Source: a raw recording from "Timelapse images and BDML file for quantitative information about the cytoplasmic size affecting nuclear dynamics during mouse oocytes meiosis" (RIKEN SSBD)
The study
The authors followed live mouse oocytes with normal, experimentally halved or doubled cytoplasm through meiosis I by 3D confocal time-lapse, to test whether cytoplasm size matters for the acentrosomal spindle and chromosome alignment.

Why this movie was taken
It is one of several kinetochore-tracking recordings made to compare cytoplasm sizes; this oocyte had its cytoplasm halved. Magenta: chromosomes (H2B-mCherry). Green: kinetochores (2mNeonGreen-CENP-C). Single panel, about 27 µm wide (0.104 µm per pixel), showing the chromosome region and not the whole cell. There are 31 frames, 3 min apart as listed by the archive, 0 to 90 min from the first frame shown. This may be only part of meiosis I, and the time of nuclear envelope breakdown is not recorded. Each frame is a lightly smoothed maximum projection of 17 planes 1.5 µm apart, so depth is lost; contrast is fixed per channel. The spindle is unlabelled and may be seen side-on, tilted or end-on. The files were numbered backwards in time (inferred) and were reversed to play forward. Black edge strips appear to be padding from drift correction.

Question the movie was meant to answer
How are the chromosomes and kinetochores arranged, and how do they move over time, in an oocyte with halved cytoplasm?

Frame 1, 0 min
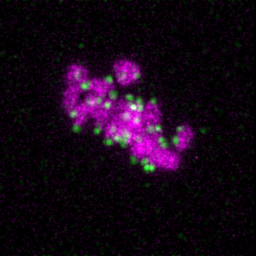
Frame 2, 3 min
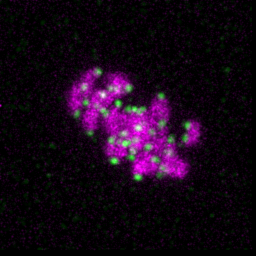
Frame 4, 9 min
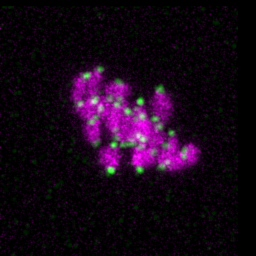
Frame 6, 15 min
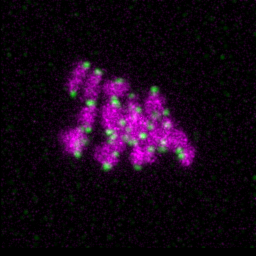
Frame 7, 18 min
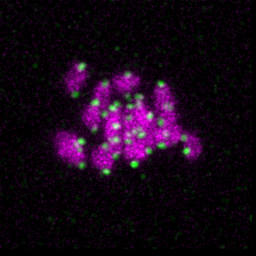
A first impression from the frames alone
The spindle seems to rock out of its starting orientation and return to it before the homologues separate. The frames show kinetochore axes and chromatin columns leaning one way at about 12 min, swinging through vertical to the opposite lean by about 36 to 48 min, then reversing past vertical from 54 min to lean the first way again by 69 to 87 min. The band is seen nearly edge-on at 0 to 9 min and at 75 to 84 min, with its long axis in almost the same direction both times. The group is broad and scattered in between. The simplest inference is that a largely formed plate made an excursion in plane and depth and came back, not that alignment was lost and regained. A return to the same orientation suggests a restoring influence (cortex, cell shape or actin) more than free tumbling. A halved oocyte, with less room around the spindle, makes this worth asking, but one oocyte cannot show a size effect. The whole oocyte rocking in its chamber would look the same.

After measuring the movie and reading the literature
Chromosome plate tips, turns and turns back
In one half-sized mouse egg the chromosome group seems to tip towards the viewer, turn one way and then turn back to near or past its starting direction, but whether the spindle or the whole egg moved, and whether anything pulled it back, cannot be tested in this film.

What cannot be tested comes first. The frames are projections of the chromosome region, without a cell outline, so turning of the spindle cannot be told from rolling of the oocyte, and tilt in depth can only be inferred. This is one event in one oocyte.

The swing is seen. Two registrations, not independent because they use the same images, put the group about 48° round at 48 min and then reversing. Hand-picked kinetochore-pair axes agree in sign: about 75-87° at 6-12 min, 103-109° at 21-27 min, near vertical at 48-57 min and 24-50° at 84-87 min.

The return is looser than the first reader wrote. By registration the group at 87 min is 2-8° past frame 1, by the long axis of the band 17° past, and by pair axes 40-50° past their 6-12 min value. The measures disagree partly because, early on, the band and the pair axes differ by about 25°: the first group was not a finished plate. Anaphase then ends the record, so whether the axis would have settled is unknown. A restoring influence is neither shown nor excluded.

The scatter in mid-movie is mostly, by inference, a plate seen obliquely. The long dimension hardly alters while the short one swells from 1.8 to 3.0 um and falls to 1.6 um. A tilted disc predicts the shortening of the pairs at 21, 33, 39 and, less closely, 54 min. It does poorly at 48 min and for the single pairs at 63-78 min, and one bivalent lies off the plate at 57-72 min. Congression is therefore mixed in. Projection could by itself make an aligned plate look scattered, and is the heart of this explanation; it would not by itself rotate the pair axes, although tilt can exaggerate in-plane swing.

In the other movies, reorientation appears in 5 of 5, but an equal out-and-back within 90 min in 0 of 5 (best 20-40°, unreliable early frames excluded). Main's 64° range is above every other median (32-52°) and within their maxima (52-84°). One control goes side-on, end-on and side-on. With one reversal, chosen for being striking and reached by 1-2% of shuffles, wandering is the default and no size effect can be claimed.

The nearest opened paper, PMC8077531, says the mouse meiosis I spindle does not rotate or oscillate in metaphase. This oocyte would contradict it only if its outline stayed still. The source paper could not be opened. I score it low: real apparent motion, cause open.

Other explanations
1. Whole oocyte rolling in the dish: about as likely (45%) as the spindle turning inside the cell (45%), mix 10%; untestable without an outline.
2. True scatter and recovery with a fixed axis: ~15% as main cause; the pair axes rotate and mid-movie pairs shorten roughly as a tilted disc predicts, but 48-78 min fits poorly and stray bivalents are real.
3. Restoring force from cortex or actin: ~10%; 0 of 5 other movies repeat an equal reversal, and pair axes overshoot by 40-50°, but registration ends within 2-8° of frame 1, so it is not excluded.
4. Random wandering with one reversal picked for being striking: the default; shuffled steps give as much in 1-2% of runs, uncorrected for selection.
5. Drift correction or splice: ~2%; translation cannot rotate pair axes.
6. Reversed time order: ~3%; control L19 starts as a nucleus and doubled L2 ends in anaphase, and main ends like L9 and L2.
7. Effect of halving: not testable with one such reversal; turning also occurs in the two controls and one doubled oocyte.

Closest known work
Nearest: PMC8077531 (passages opened; Myosin-X, mouse oocyte) states that the mouse meiosis I spindle 'does not undergo oscillatory movements or rotation during metaphase'. Same species and stage; it had cell context, this movie does not. What is left as new: one oocyte whose chromosome group turns out and back by about 48°, which would contradict that statement only if the cell itself did not turn.
PMC6959240 (passages opened): migration model with a rotational degree of freedom; no rocking reported in those passages.
PMC7125192 (passage opened): separates spindle from oocyte movement with both centroids, the control missing here.
PMC7253481 (opened): same laboratory; search words gave nothing on rotation.
PMC8448345 (not opened; abstract only): meiosis II spindle rotation after activation; different division.

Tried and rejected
Rank-3 rigid-rotation test on linked tracks: residual 0.17-0.24 um in main, 0.16-0.21 um in a halved prometaphase stretch, so not discriminating. Red structure-tensor axis: coherence 0.03-0.30, rough support only. Bleaching as a time arrow: confounded by projection and stage. My earlier claim that overshoot argues firmly against a return was withdrawn: registration at 87 min is within 2-8° of the start. My earlier claim that the amount of turning is ordinary was narrowed: main exceeds every other movie's median.

